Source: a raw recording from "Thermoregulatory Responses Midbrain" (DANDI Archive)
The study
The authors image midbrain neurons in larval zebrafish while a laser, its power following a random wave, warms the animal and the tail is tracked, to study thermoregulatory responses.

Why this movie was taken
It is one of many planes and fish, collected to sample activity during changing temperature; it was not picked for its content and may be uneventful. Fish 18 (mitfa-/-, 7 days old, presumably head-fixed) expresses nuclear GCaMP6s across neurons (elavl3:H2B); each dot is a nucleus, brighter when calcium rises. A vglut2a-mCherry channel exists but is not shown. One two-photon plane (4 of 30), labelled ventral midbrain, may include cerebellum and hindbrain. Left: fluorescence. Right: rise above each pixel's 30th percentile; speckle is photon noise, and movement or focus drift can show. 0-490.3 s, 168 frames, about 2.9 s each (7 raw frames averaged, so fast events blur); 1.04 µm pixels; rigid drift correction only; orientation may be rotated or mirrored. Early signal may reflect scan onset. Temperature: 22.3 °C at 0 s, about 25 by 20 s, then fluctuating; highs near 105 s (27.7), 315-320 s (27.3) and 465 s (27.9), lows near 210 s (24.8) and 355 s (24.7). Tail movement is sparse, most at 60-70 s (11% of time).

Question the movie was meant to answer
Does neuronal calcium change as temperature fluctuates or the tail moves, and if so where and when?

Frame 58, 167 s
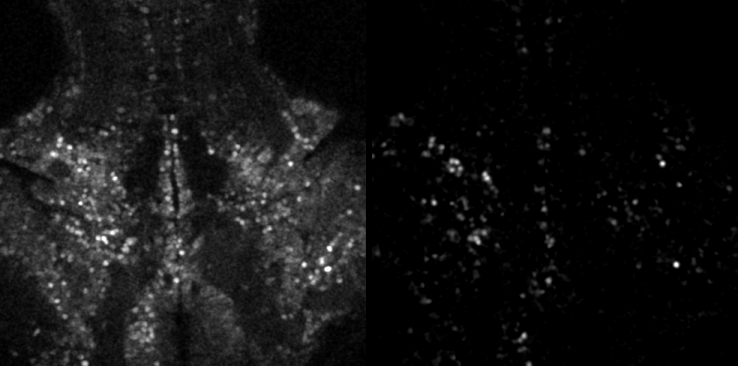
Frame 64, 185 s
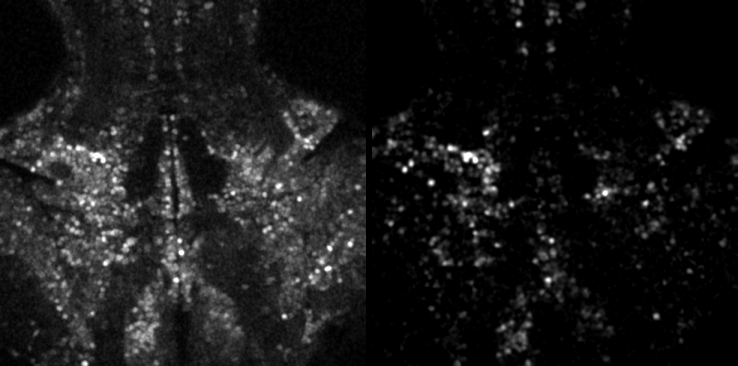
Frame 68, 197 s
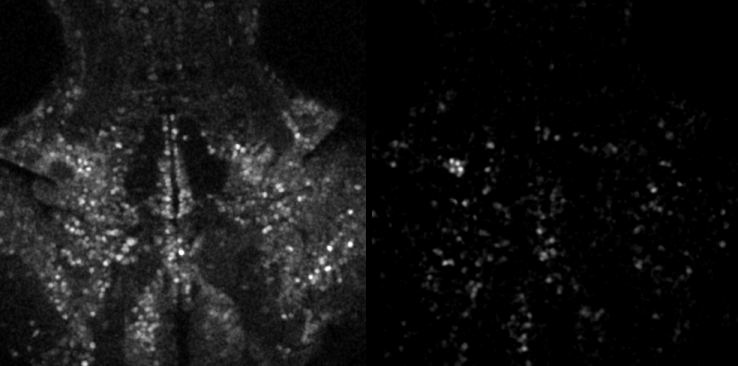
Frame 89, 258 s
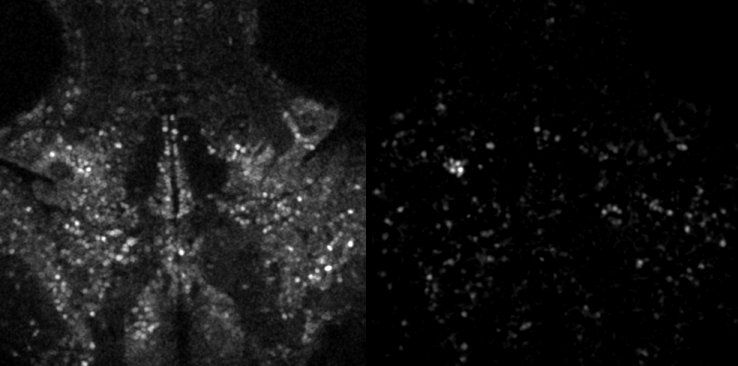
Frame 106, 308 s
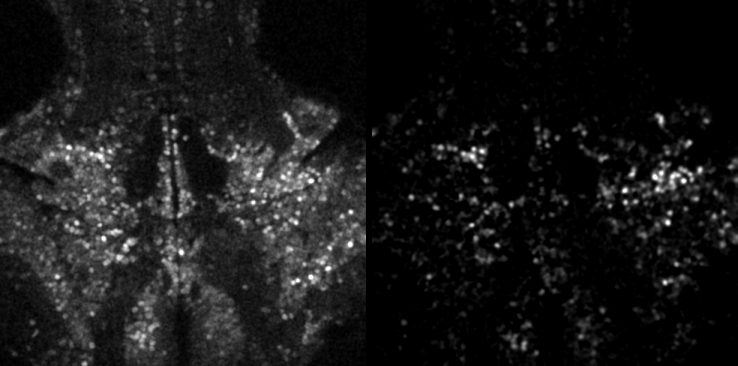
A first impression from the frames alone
Movement-linked bursts seem to recruit different subsets: some include a fixed triad of lateral neurons, others do not. Seen: the same two or three adjacent nuclei light up in the bursts at 185, 250, 294, 379, 437 and 461 s, in the same arrangement. They are weak or missing in bursts at 106, 153 and 223 s, and not distinct at 317 s, although the paired columns fire in these too. At 106 and 317 s the medial chain on that side dominates instead. Known: larval zebrafish use different brainstem neurons for left turns, right turns and forward swims. Inference: the common burst may hide two or more movement types, with the triad marking one of them. Pooling all bursts, as the summary does, would average this away. The sorting comes from a subset of frames and was done by eye.

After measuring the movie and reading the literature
Neuron trio joins nearly every movement burst, at varying strength
Three neighbouring neurons in a larval zebrafish brain, thought to join only some movement-linked bursts, rose in 15 or 16 of 17 of them at varying strength; whether that strength depends on the kind of movement could not be tested.

The decisive test could not be run: comparing each burst with the direction, vigour and duration of its tail movement. Only 10 s averages of tail activity were available, so what follows concerns which cells joined, not why.

The trio is real. Three nuclei lateral to a small rosette rise together (r 0.83-0.93) and fade over several frames. Whole-frame shifts are tiny.

It does not skip bursts as described. The trio mean exceeded every quiet window in 16 of 17 bursts, or 15 of 17 after subtracting its surround; single nuclei passed in 13-16. Raw amplitudes in the reader's two lists overlap. At 153 and 223 s the still was the onset frame and the trio peaked one frame later. Only 106 s was truly weak among those named. There the medial chain was bright, but it had been rising since about 94 s, before the burst.

Part of the reader's impression survives. Relative to the other movement cells, the trio was weaker in the "without" list (1.6-3.9) than in the "with" list (4.7-7.1; 4 v 6 bursts, chosen by eye), and none of 77 other motor cells separated these lists as strongly. Over 16 bursts this gain is spread from 0.6 to 7.1 without an evident gap. Its first four values are the lowest except none later, which may partly reflect slow focus change.

Two movement types were not found. A mixture test preferred one group, though its power was only 33-87%. Clustering motor cells split off single bursts, while injected types came back as balanced splits. That selection favoured shared activity, so I repeated it without selection. A 6/10 split appeared, with a stronger trio in the six (p 0.02), but it did not hold between random halves of the cells (agreement 0.34; random times 0.56) or in motor cells alone.

Could the processing have produced this? Averaging seven frames (2.9 s) can merge bouts and splits a burst between frames; the excerpted stills then gave false absences. The single plane is not a projection. Baseline subtraction and display scaling in the right panel do not create the effect, since I measured the left panel after undoing its gamma, but these remain 8-bit display values.

Inference: graded recruitment within a common movement population, about 0.6. The nearest opened paper, PMC3752323, reports graded, direction-specific neurons without shifting subsets. The source study, PMC10310322, already separates starts, vigour and direction. Only this trio's position and variable gain are left as new.

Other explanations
1. Triad gain is tuned to a continuous movement feature such as turn angle. For: gain varies in a way unlike most of 77 motor cells. Against: no link to left-right balance of the columns (rho -0.14, p 0.59), a weak stand-in for direction; after 140 s its coupling to the population is ordinary (48th-75th percentile). Likelihood 0.25; not excluded.

2. Triad marks a discrete movement type (the reader's reading). For: gain separation of the two lists (6 v 4 bursts). Against: at least 15 of 17 bursts include it, no gap in gain, no reliable burst clusters. Likelihood 0.10; test has limited power.

3. Movement artefact or temperature. Against artefact: round nuclei, multi-frame decay, signal remains after surround subtraction; but frame 23 (65 s) is blurred. Against temperature: r 0.32 for triad, 0.39 for columns; gain rho 0.07. Likelihood 0.05.

Contributor to any of these: slow focus change before about 110 s may explain the low early gain. Local quiet images correlate 0.78-0.91 early to late, 0.98 between late windows. Against: triad resting brightness hardly changed, and cell activity also alters the image. About 0.4 that it contributes. It cannot explain the lower gain at 153, 223 and 317 s.

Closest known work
PMC3752323 (opened, passages) is nearest: hindbrain projection neurons are direction-specific and graded by turn angle, with no shifting subset for different turn strengths. Same: fixed cells at varying strength. Differs: identified hindbrain cells with motor-nerve recording.

PMC10310322 (opened in part): source study. Same dataset; separates start, vigour and direction neurons across 25 fish, with the full tail trace.

PMC4841782 (opened, passages): brain-wide maps of cells tuned to swim amplitude or direction; nMLF follows amplitude, not direction. Differs: direction measured, no temperature stimulus.

PMC3674334 (abstract only, not opened): laterally selective hindbrain populations.

Left as new: only the position and variable gain of this one unidentified trio in one fish.

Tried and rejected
Two-component mixture on triad amplitude and gain: one preferred, power 0.33-0.87.
K-means on motor cells: splits off one burst. Its silhouette p-value missed injected types (p 0.70-1.0), so is ignored; after 140 s it was 0.04, again with one burst split off. Injected types were recovered as 7/7 splits, label match 0.86-1.0.
K-means without motor selection: 6/10 split, unreliable.
Second component: above shuffled residuals in all four movies tested, so not specific to this movie.
Specificity of joining: 39 of 758 neighbouring trios and 19 of 762 cells also pass 16 of 17 or more; motor-cell median 14 of 17.
Gain against column balance, temperature, its rate of change, time: none below p 0.05, but early versus late differs.
Possible mirror cell (318,173): large at 223 and 314 s only, r 0.06 with triad.
A first cross-movie script failed and was rerun.
Not run: comparison with tail direction, vigour and duration per bout; other planes of this fish. Neither was available.
Limits: 17 hand-picked bursts; motor bursts and gain were defined within the same movie.

